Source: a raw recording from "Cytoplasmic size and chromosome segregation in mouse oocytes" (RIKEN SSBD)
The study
The authors artificially halve or double the cytoplasm of mouse oocytes, film them with controls through meiosis I, and ask whether cytoplasmic size affects the spindle and chromosome segregation.

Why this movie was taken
It is one of many recordings made to compare oocytes of different cytoplasmic size. Which group this one belongs to was not recorded, nor was the stage at the first frame. Left panel: confocal fluorescence, a maximum projection of 11 planes 4 µm apart; green (EGFP) is probably spindle microtubules and magenta (mCherry) probably chromosomes, both inferred. Right panel: transmitted light, middle plane only. 199 frames, about 4.87 min apart, 0 to 963.8 min; field 53 µm, so a whole oocyte may not fit. Whole-field jumps are probably the microscope re-centring on the chromosome signal, so do not assume that the same region or cell stays in view. 21 frames are missing and black. Images are smoothed (gamma 0.8) with one fixed contrast per channel; weak signal may be mostly background, and bleaching is uncorrected. The movie was not selected for its content and may be uneventful.

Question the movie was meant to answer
How do the green and magenta signals change in form, position and arrangement over time, and does the cell divide during the recording?

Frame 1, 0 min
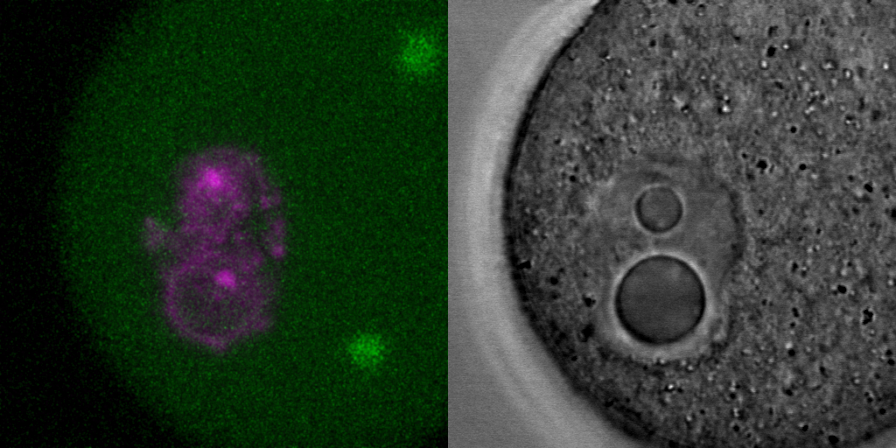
This is a mouse oocyte in prophase I arrest, with its replicated, recombined homologues still inside a large nucleus, the germinal vesicle. When CDK1 activity rises, the nuclear envelope normally breaks down and chromosomes condense. Mouse oocytes lack centrioles, so acentriolar microtubule-organising centres (MTOCs) and chromatin build the spindle. It then moves to the cortex, where anaphase I separates homologues and a small polar body is pinched off. The experiment asks whether cytoplasmic volume alters spindle assembly and the fidelity of that separation.

Here the nucleus appears intact: transmitted light shows a smooth, granule-free nucleoplasm with a defined border, holding one large and one small nucleolus. It lies off-centre, nearer the visible cortex. The probable chromatin label forms a shell around the large nucleolus, with two bright clumps that are probably pericentromeric heterochromatin. This resembles the surrounded-nucleolus configuration, known from other work to mark transcriptionally quiet, fully grown oocytes. Loose strands and patches extend through the rest of the nucleus, with no separate condensed bivalents.

The microtubule reporter is diffuse through the cytoplasm, apart from two foci away from the nucleus, probably cytoplasmic MTOCs with short microtubules. No spindle exists yet. The cell extends beyond the field, but its visible cortex curves like a sphere about 60–63 µm across, against the 70–80 µm reported for mouse oocytes (PMC4728387). That would suit a halved oocyte, but if its equator lies outside the imaged depth the cell is larger, so its group stays unproven.

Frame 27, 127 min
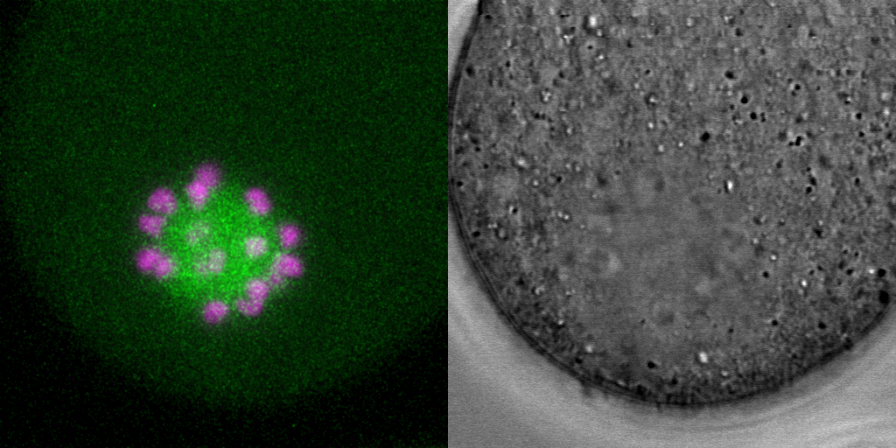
The oocyte has resumed meiosis and is building its first spindle. The nuclear border is still visible at 10 min and gone at 15 min, so the envelope broke down between these times, presumably as CDK1 activity rose; the nucleoli dissolve by 24 min. The chromatin meanwhile condenses into two bright clumps, and a faint microtubule patch appears between them at 24 min.

By 63 min microtubules fill the space between the chromosomes. By about 75–80 min they form a dense ball, with the clumps resolved into separate bodies, probably bivalents, mostly around its edge. This matches the outward movement described in other mouse oocytes, where growing microtubules carry chromosomes to the ball's surface. Ran-GTP near chromatin and MTOCs probably drive this growth.

From 107 to 127 min the ball stays about 14 µm across and nearly round. No two-pole axis is visible, although an end-on bipolar spindle could also look round. A granule-poor zone surrounds the assembly, suggesting organelle exclusion. Of the earlier cytoplasmic foci, one is still seen at 15 min and neither at 24 min; they may have been recruited or left the imaged volume.

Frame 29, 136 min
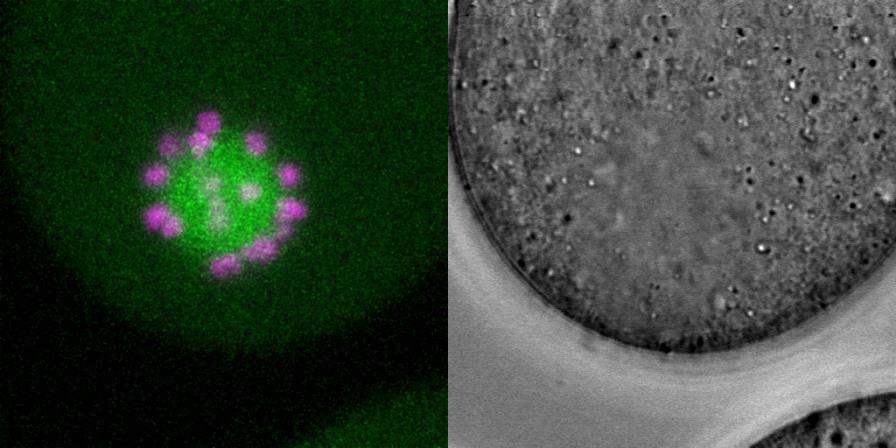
The spindle precursor holds its form over these nine minutes: a round microtubule ball with most of the probable bivalents on its surface and no visible poles or elongation. Individual bivalents shift slightly, and neighbours along one edge draw close or overlap. This suggests that motors and growing microtubules still push and pull on them without sustained movement in one direction.

A few bivalents overlie the middle of the ball. In a projection, these could sit on its near or far surface. In other mouse oocytes, the bivalents next form a belt around the elongating spindle. A belt seen end-on would also look like a ring, so that step cannot be excluded here.

The assembly has not migrated: it and the cortex are displaced together, with little change in the gap between them, so the field moved. That shift brings a neighbouring cell into view, probably another oocyte, with diffuse reporter in its cytoplasm; this is not a division product.

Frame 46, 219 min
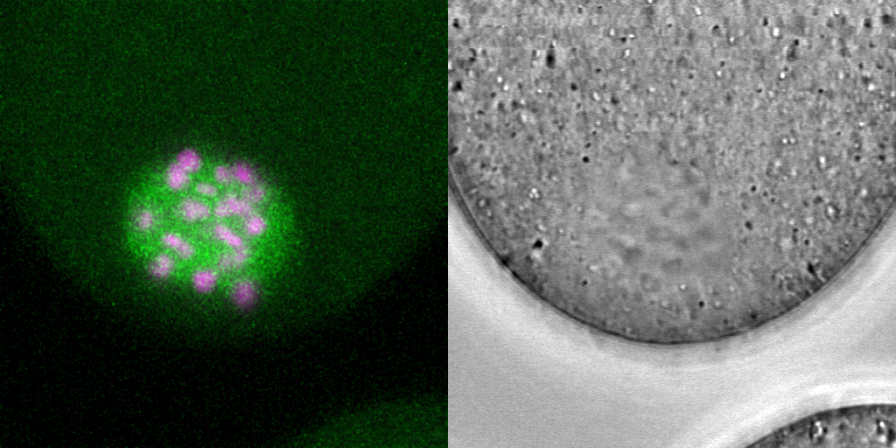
The spindle is now becoming bipolar and the bivalents come under tension. Up to 151 min the oocyte keeps its compact microtubule ball; by 175 min this broadens, and many bivalents lie over its interior. By 190 min the spindle is an elongated barrel, roughly 24 µm long, with stretched bivalents parallel to its long axis. Kinesin-5 and other motors probably slide antiparallel microtubules and sort MTOCs toward two poles, while kinetochores pull homologues still joined at chiasmata. A tilt bringing an end-on spindle into view could contribute, but the growth and stretching favour bipolarisation.

After 190 min the bivalents' main orientation turns and the spindle looks shorter, so it has probably rotated, perhaps partly in depth. The bivalents remain scattered across a broad zone, without a tight metaphase plate or separated homologue sets; the oocyte has not divided.

The spindle's centre lies about 4 µm nearer the visible cortex, a possible start to migration, although a shifted focal plane could mimic this.

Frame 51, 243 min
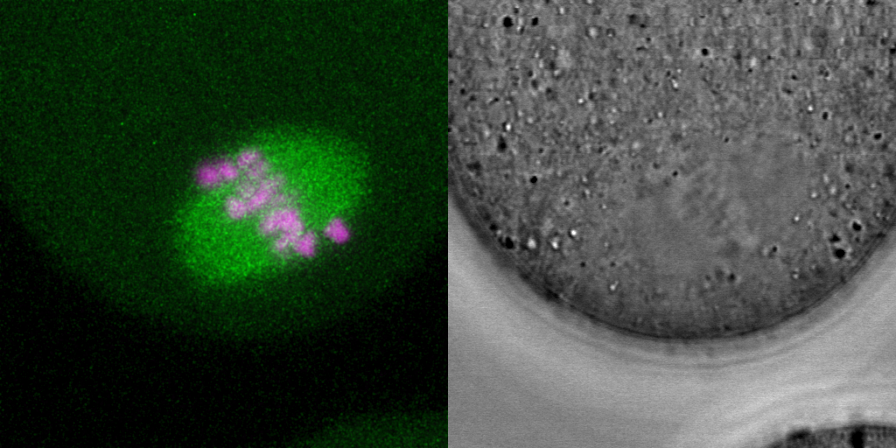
The bivalents are congressing: the broad zone at 219 min narrows to a ragged band across the middle of the spindle by 234–243 min, approaching metaphase I. Individual bivalents in the band lie along the spindle axis, consistent with kinetochores of joined homologues being pulled toward opposite poles. Chromokinesins and kinetochore motors such as CENP-E probably help bring them to the equator.

Spindle rotation contributes. The spindle lengthens in projection from about 20 to 25 µm, close to its 190 min length, so it has probably tilted back toward the image plane, turning the plate edge-on. It also swings between 234 and 243 min.

Alignment is incomplete. A bivalent lagging on one side until 234 min is no longer distinct from the band, while another now lies outside it at the spindle margin. The broad-ended barrel fits an acentriolar spindle.

The spindle shifts sideways without approaching the visible cortex, weakening my earlier suggestion of migration. No homologue separation or division is visible.

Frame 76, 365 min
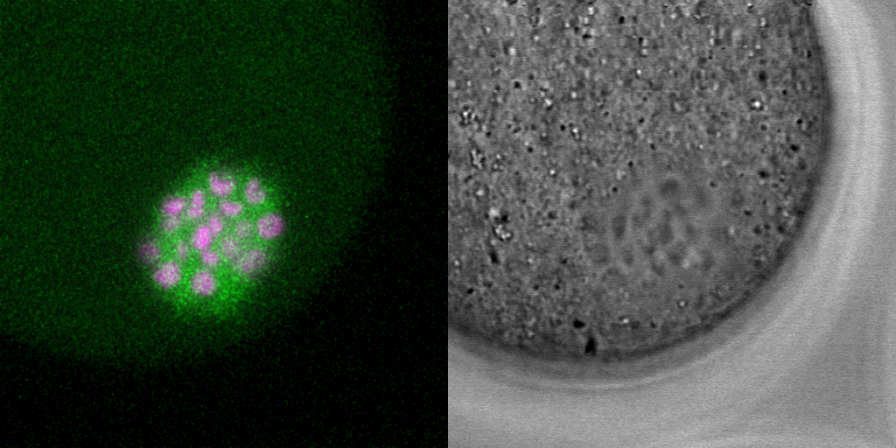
The spindle is probably turning end-on within the cytoplasm while keeping its bivalents in a metaphase-like plate. The plate is nearly edge-on at 243 min, oblique at 263 min, and opens gradually into a disc by 365 min. The microtubule outline meanwhile shortens from about 25 to 18 µm. About 17–20 separate bodies can be counted, some overlapping, consistent with the mouse's 20 bivalents. They fill the disc as well as its rim, unlike the earlier mostly peripheral arrangement. Transmitted light also shows many of them together in the middle plane.

Collapse of the poles could also round the spindle, but the gradual change and the orderly spread of bivalents favour rotation. Actin-driven cytoplasmic forces may turn it; the oocyte itself may also have rolled.

The spindle lies perhaps a few micrometres nearer the visible cortex, but migration along its axis would now be hidden in depth, as would early homologue separation. No cleavage or polar body is visible.

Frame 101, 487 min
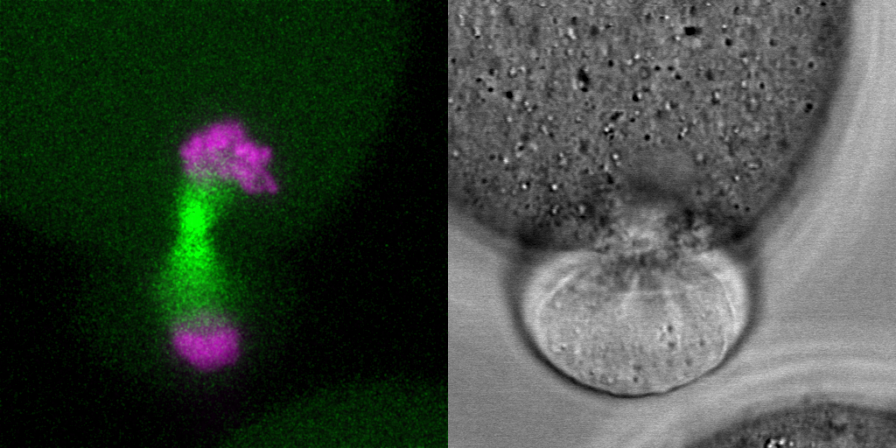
The oocyte has completed homologue separation and is extruding its first polar body. At 404 min bivalents still cross the middle of an obliquely viewed spindle, supporting rotation rather than pole collapse earlier. At 423 min they still form one set; at 428 min two chromosome groups lie about 11 µm apart and the nearby cortex bulges, so separation became visible within about five minutes. The APC/C probably triggered it by activating separase, which cuts arm cohesin.

By 448 min each set is compact. In projection they are still about 11 µm apart, at the ends of a bright, curved bundle of midzone microtubules, probably because the dividing spindle is tilted in depth. By 467 min the bundle is straight and the sets lie 22–25 µm apart. Its antiparallel microtubules probably help direct RhoA and actomyosin contraction. By 487 min their narrow waist lies at the neck of a polar body about 28 µm wide. This bridge suggests abscission is unfinished.

The retained chromosomes have spread into an irregular mass, perhaps beginning meiosis II rearrangement, while the polar-body set stays compact. No lagging chromatin is evident, but merged sets prevent counting, so correct segregation is unproven.

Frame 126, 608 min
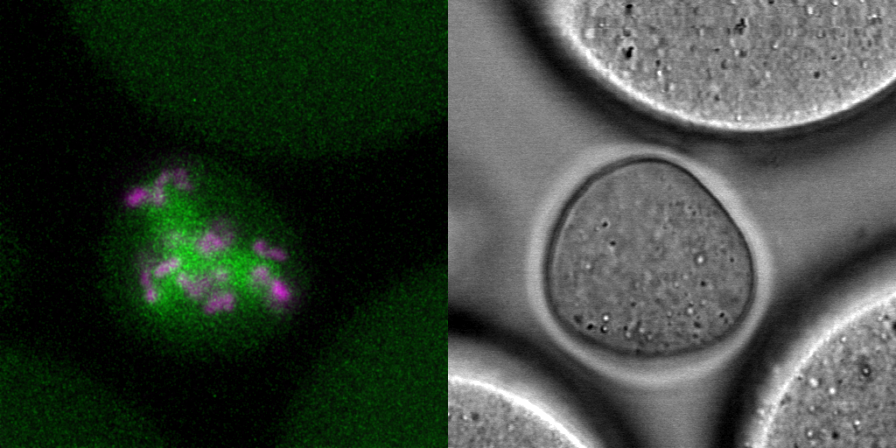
The oocyte has moved directly from meiosis I into meiosis II. From 506 to 516 min the midzone microtubules taper to a thread between the cells; by 526 min that bridge is gone and each chromosome set has its own microtubule array. Final membrane abscission is not resolved.

By 540 min the oocyte has a barrel-shaped spindle, soon about 20 µm long and lying roughly parallel to the nearby cortex, as is known for metaphase II in the mouse (PMC8448345). Its chromosomes form a band across it by 570 min and a tighter plate by 584 min. No nucleus reforms in between, probably because renewed cyclin B synthesis and Emi2 restore CDK1 activity.

The polar body shares this M-phase-like state. Its compact set at 526 min resolves into separate chromosomes, which by 608 min are scattered over an irregular, branched array without an equator. It probably lacks enough MTOC material or balanced motor forces for two poles, though projection could hide an axis.

From about 594 min the field follows the polar body, leaving the oocyte's spindle out of view, so a lasting metaphase arrest cannot be confirmed.

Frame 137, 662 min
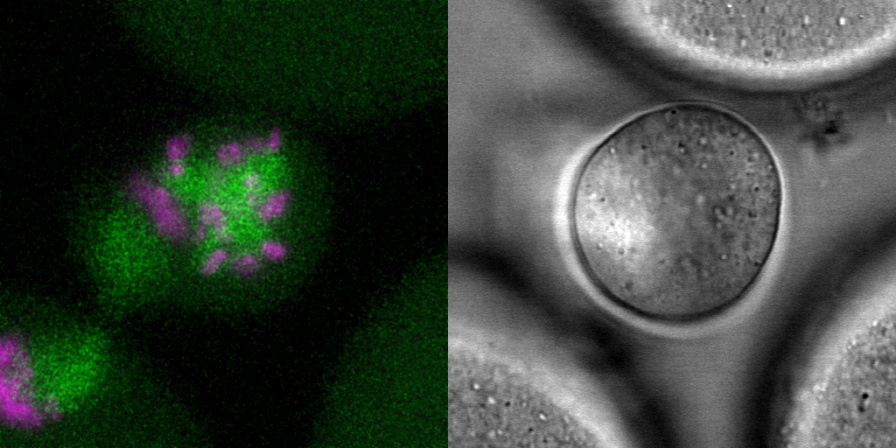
The tracked polar body remains M-phase-like but still fails to organise a stable two-pole spindle. Its microtubule array goes from three-cornered at 633 min to a narrow, elongated one at 643 min, then broadens again, with separate chromosomes around its edge and over its interior at 662 min. Motors and microtubule turnover are probably rearranging the array without settling an axis, although tumbling of a flattened array would also change its outline.

A second division comes into view beside it from 643 min. Two chromosome sets lie about 27 µm apart by 662 min, the inner one in the adjacent oocyte, with microtubule masses meeting at a narrow waist near its edge. This resembles telophase I with a polar body emerging, in a neighbour that divides about 200 min after the first oocyte. It is very unlikely to be the parent: that oocyte lay on the polar body's other side at 604 min, with this neighbour already in view, and the cells keep that arrangement at 662 min.

The emerging body swings toward the tracked one and overlaps it at another depth, so its chromosomes are not joining this polar body. The tracked body's brief flattening at 652 min may reflect contact.

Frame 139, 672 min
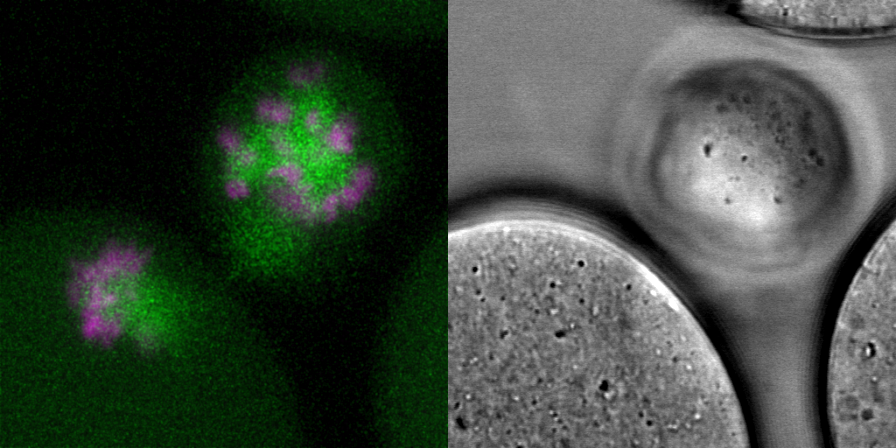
The neighbouring oocyte is moving out of telophase, with its retained chromosomes loosening rather than packing into a nucleus. By 672 min they form an irregular mass 10–12 µm across, with microtubules on the side facing the tracked polar body. The first oocyte passed through a similar state soon after its anaphase I, so this favours meiosis I leading directly into meiosis II here too.

The two microtubule masses no longer clearly meet at a waist, probably because midzone bundles are thinning, although a shift in imaging depth could hide the link. The emerging polar body's chromosomes are not distinct at 667 min. By 672 min its microtubules lie beneath the tracked body's edge, and a blurred bar among the latter's chromosomes may be the same set, overlapping at another depth.

The tracked polar body still has scattered chromosomes and no stable spindle axis. Its broader array at 672 min probably reflects defocus and overlap, not growth.

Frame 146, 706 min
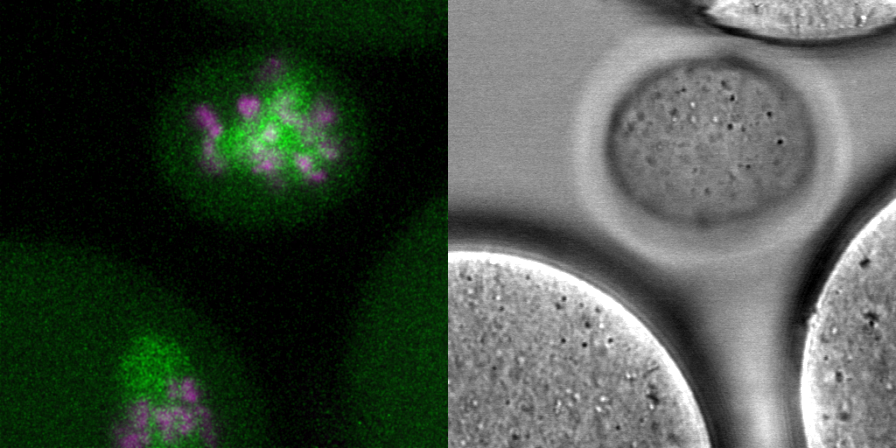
The neighbouring oocyte is rebuilding a spindle around its retained chromosomes without an intervening nucleus. At 677–681 min microtubules spread from one side of the mass into a ball about 11 µm across, with chromosomes mostly around it. By 696 min this has lengthened into a barrel of about 18 µm, probably as motors slide microtubules apart and sort MTOCs toward two poles, although rotation into view could add to the lengthening. Like the first oocyte, it is therefore passing straight from meiosis I into meiosis II. At 706 min the spindle runs out of the field, so chromosome alignment cannot be judged.

At 677 min its polar body appears apart from the tracked one, with its own compact chromosome set and microtubules, supporting the earlier overlap explanation. Its later fading probably reflects drift out of the imaged depth.

The tracked polar body still has scattered chromosomes on a changing, lobed array, with no stable axis or division.

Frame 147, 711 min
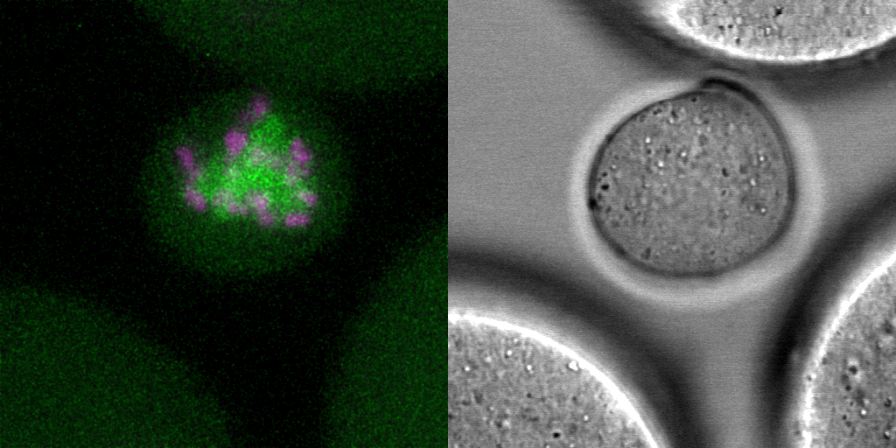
The tracked polar body makes no clear step forward over these five minutes. It remains M-phase-like, with condensed chromosomes spread around and over a lobed microtubule array that has neither an equator nor two poles. The larger chromosome bodies keep nearly the same relative arrangement, including the one near the cortex on the side facing the oocyte that is probably its parent. Microtubule attachments and chromosome-driven nucleation probably hold this multi-lobed array together for the moment, although short-lived movements between frames would be missed.

The polar body's rounder transmitted-light outline, about 23–24 µm across, need not be active rounding: neighbouring outlines shift by different amounts, so a different focal depth probably cuts it nearer its widest level. A small fold on its surface could be a cortical wrinkle or another object behind it.

The neighbouring oocyte's meiosis II spindle has left the imaged region, so its alignment and arrest remain untested. The probable parent shows a faint chromatin-like haze at the limit of the field, perhaps its own meiosis II chromosomes out of focus, too weak to stage.

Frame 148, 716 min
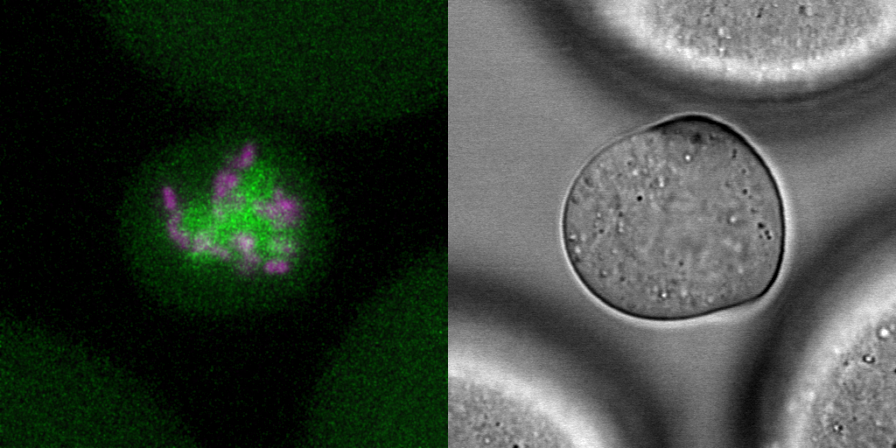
The tracked polar body keeps its disordered, M-phase-like chromosome array, while its cortex shows a shallow bulge. The larger chromosome bodies shift together with the cell, and microtubules still form a lobed array with chromosomes along its arms and no equator or two poles. The right-hand pair draws together, a small change that could be attachment dynamics or tilt. The array has now held its arrangement for ten minutes without anaphase or a second division.

The bulge lies where the fold was and runs smoothly into the cell outline, so the fold was more probably this cell's own cortex than an object behind it. It sits about 4 µm above the outermost chromosomes in projection. In mouse oocytes, chromatin near the cortex remodels actomyosin through Ran-GTP; the same could happen here, but contact with a neighbour could also deform the surface.

The outline is sharper and about 26 µm wide, while the neighbours blur, so the polar body probably lies nearer its widest level now than at 711 min, as I had suggested then.

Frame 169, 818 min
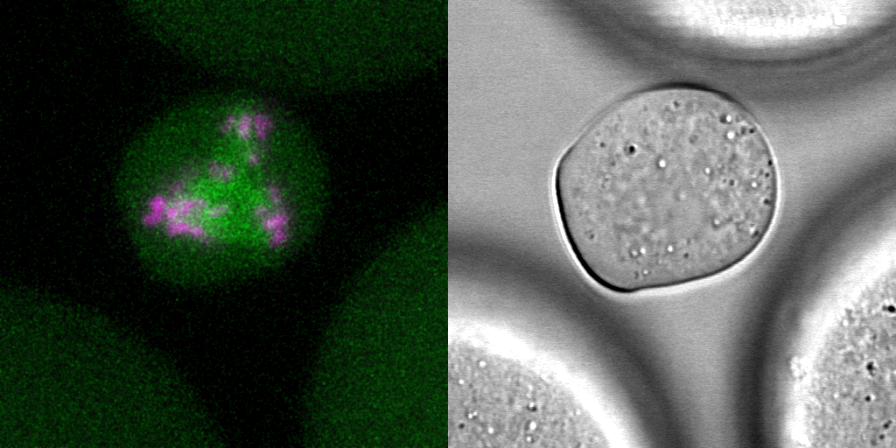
The tracked polar body still builds no bipolar spindle, but its chromosomes have gathered into three groups. Up to 784 min they are dispersed around and over a shifting microtubule array. By 798 min they collect along its arms, and by 818 min most sit at three corners about 11–13 µm apart, with a few left between. This favours a three-armed, possibly tripolar, array in which motors and kinetochore attachments draw chromosomes outward. The array is also weakening: its summed microtubule signal falls by about a quarter from 716 to 818 min. Bleaching is unlikely to explain this, because the reporter in neighbouring cytoplasm does not dim. A multipolar anaphase could look similar, but sister separation is not resolved and no furrow forms. Projection could also exaggerate the grouping.

The cortical bulge or angular edge appears at successive places around the cell, ending on the side facing open medium. The cell may be rolling, or actomyosin may be reshaping its cortex; changing granule patterns prevent a firm choice. Its final location weakens my neighbour-contact explanation. One chromosome group lies about 3–4 µm from it in projection, so chromatin-induced cortical remodelling remains possible, but another group near the cortex has no comparable bulge.

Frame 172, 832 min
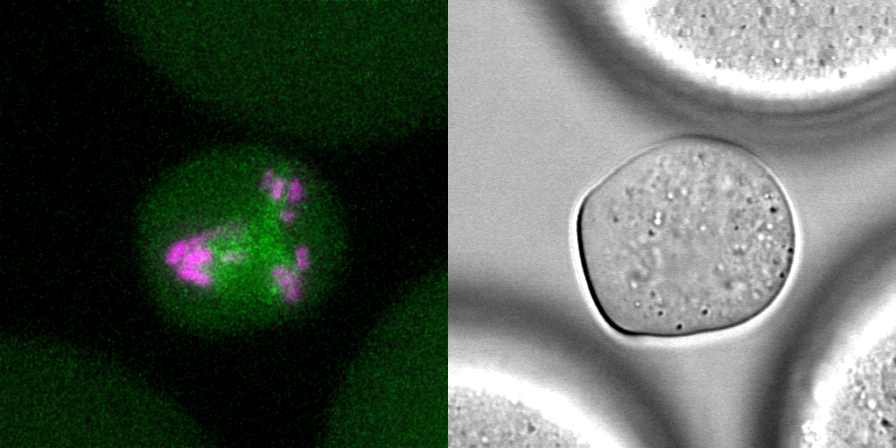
The polar body keeps its three-part chromosome arrangement and tightens it, so poleward or outward forces are probably still sorting chromosomes along the array's arms. The group beside the flattened cortex packs into a wedge whose tails point inward along the microtubules, and fewer bodies remain between groups. The other two groups still show separate condensed chromosomes, with no sign of nuclei. The groups stay about 10–14 µm apart rather than spreading further, and no furrow forms. Their tightening leaves multipolar anaphase possible, but separated sisters are not visible, and tilt could also make a group look compact.

Both the chromosome triangle and the two cortical corners turn by roughly 5–15° in the same direction. That modestly favours the whole cell rolling over local cortical reshaping. The wedge stays about 4 µm from the flattened side in projection, so chromatin-induced cortical remodelling remains plausible there, although association alone cannot establish it.

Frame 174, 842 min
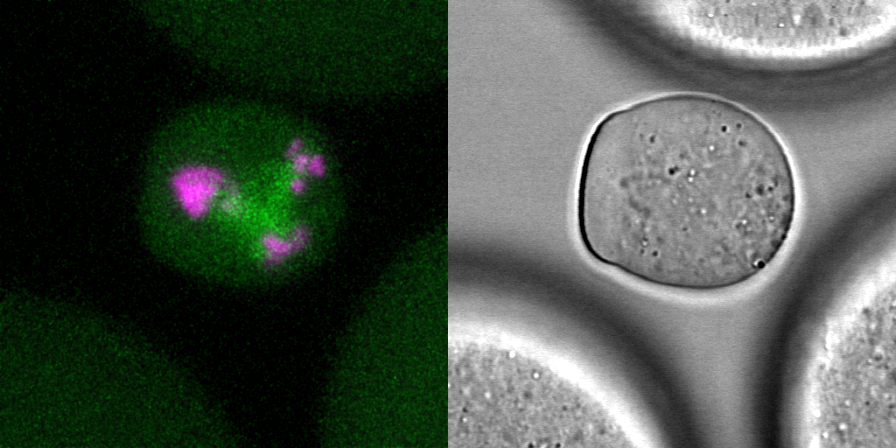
The polar body is mainly rolling as a unit rather than driving its chromosomes apart. The chromosome triangle turns by about 20° and the flattened side by roughly 15–20° in the same direction, while dark granules on the opposite side appear to follow. This strengthens my rolling interpretation for the turning. The three groups stay about 9–13 µm apart, so attachments to the still Y-shaped microtubule array probably hold them in balance. There is no progressive separation, as multipolar anaphase would predict, and no furrow between groups.

The group beneath the flattened cortex becomes a compact mass and its tails disappear, through continued clustering or tilt. The cortex over it now forms a shallow cap with shoulders and little granular cytoplasm beneath. The cap keeps its place beside this group, about 4 µm away, as the cell turns. That favours a chromatin-induced actomyosin cap, known from oocytes, but actin is unlabelled, and the other two groups still lack one.

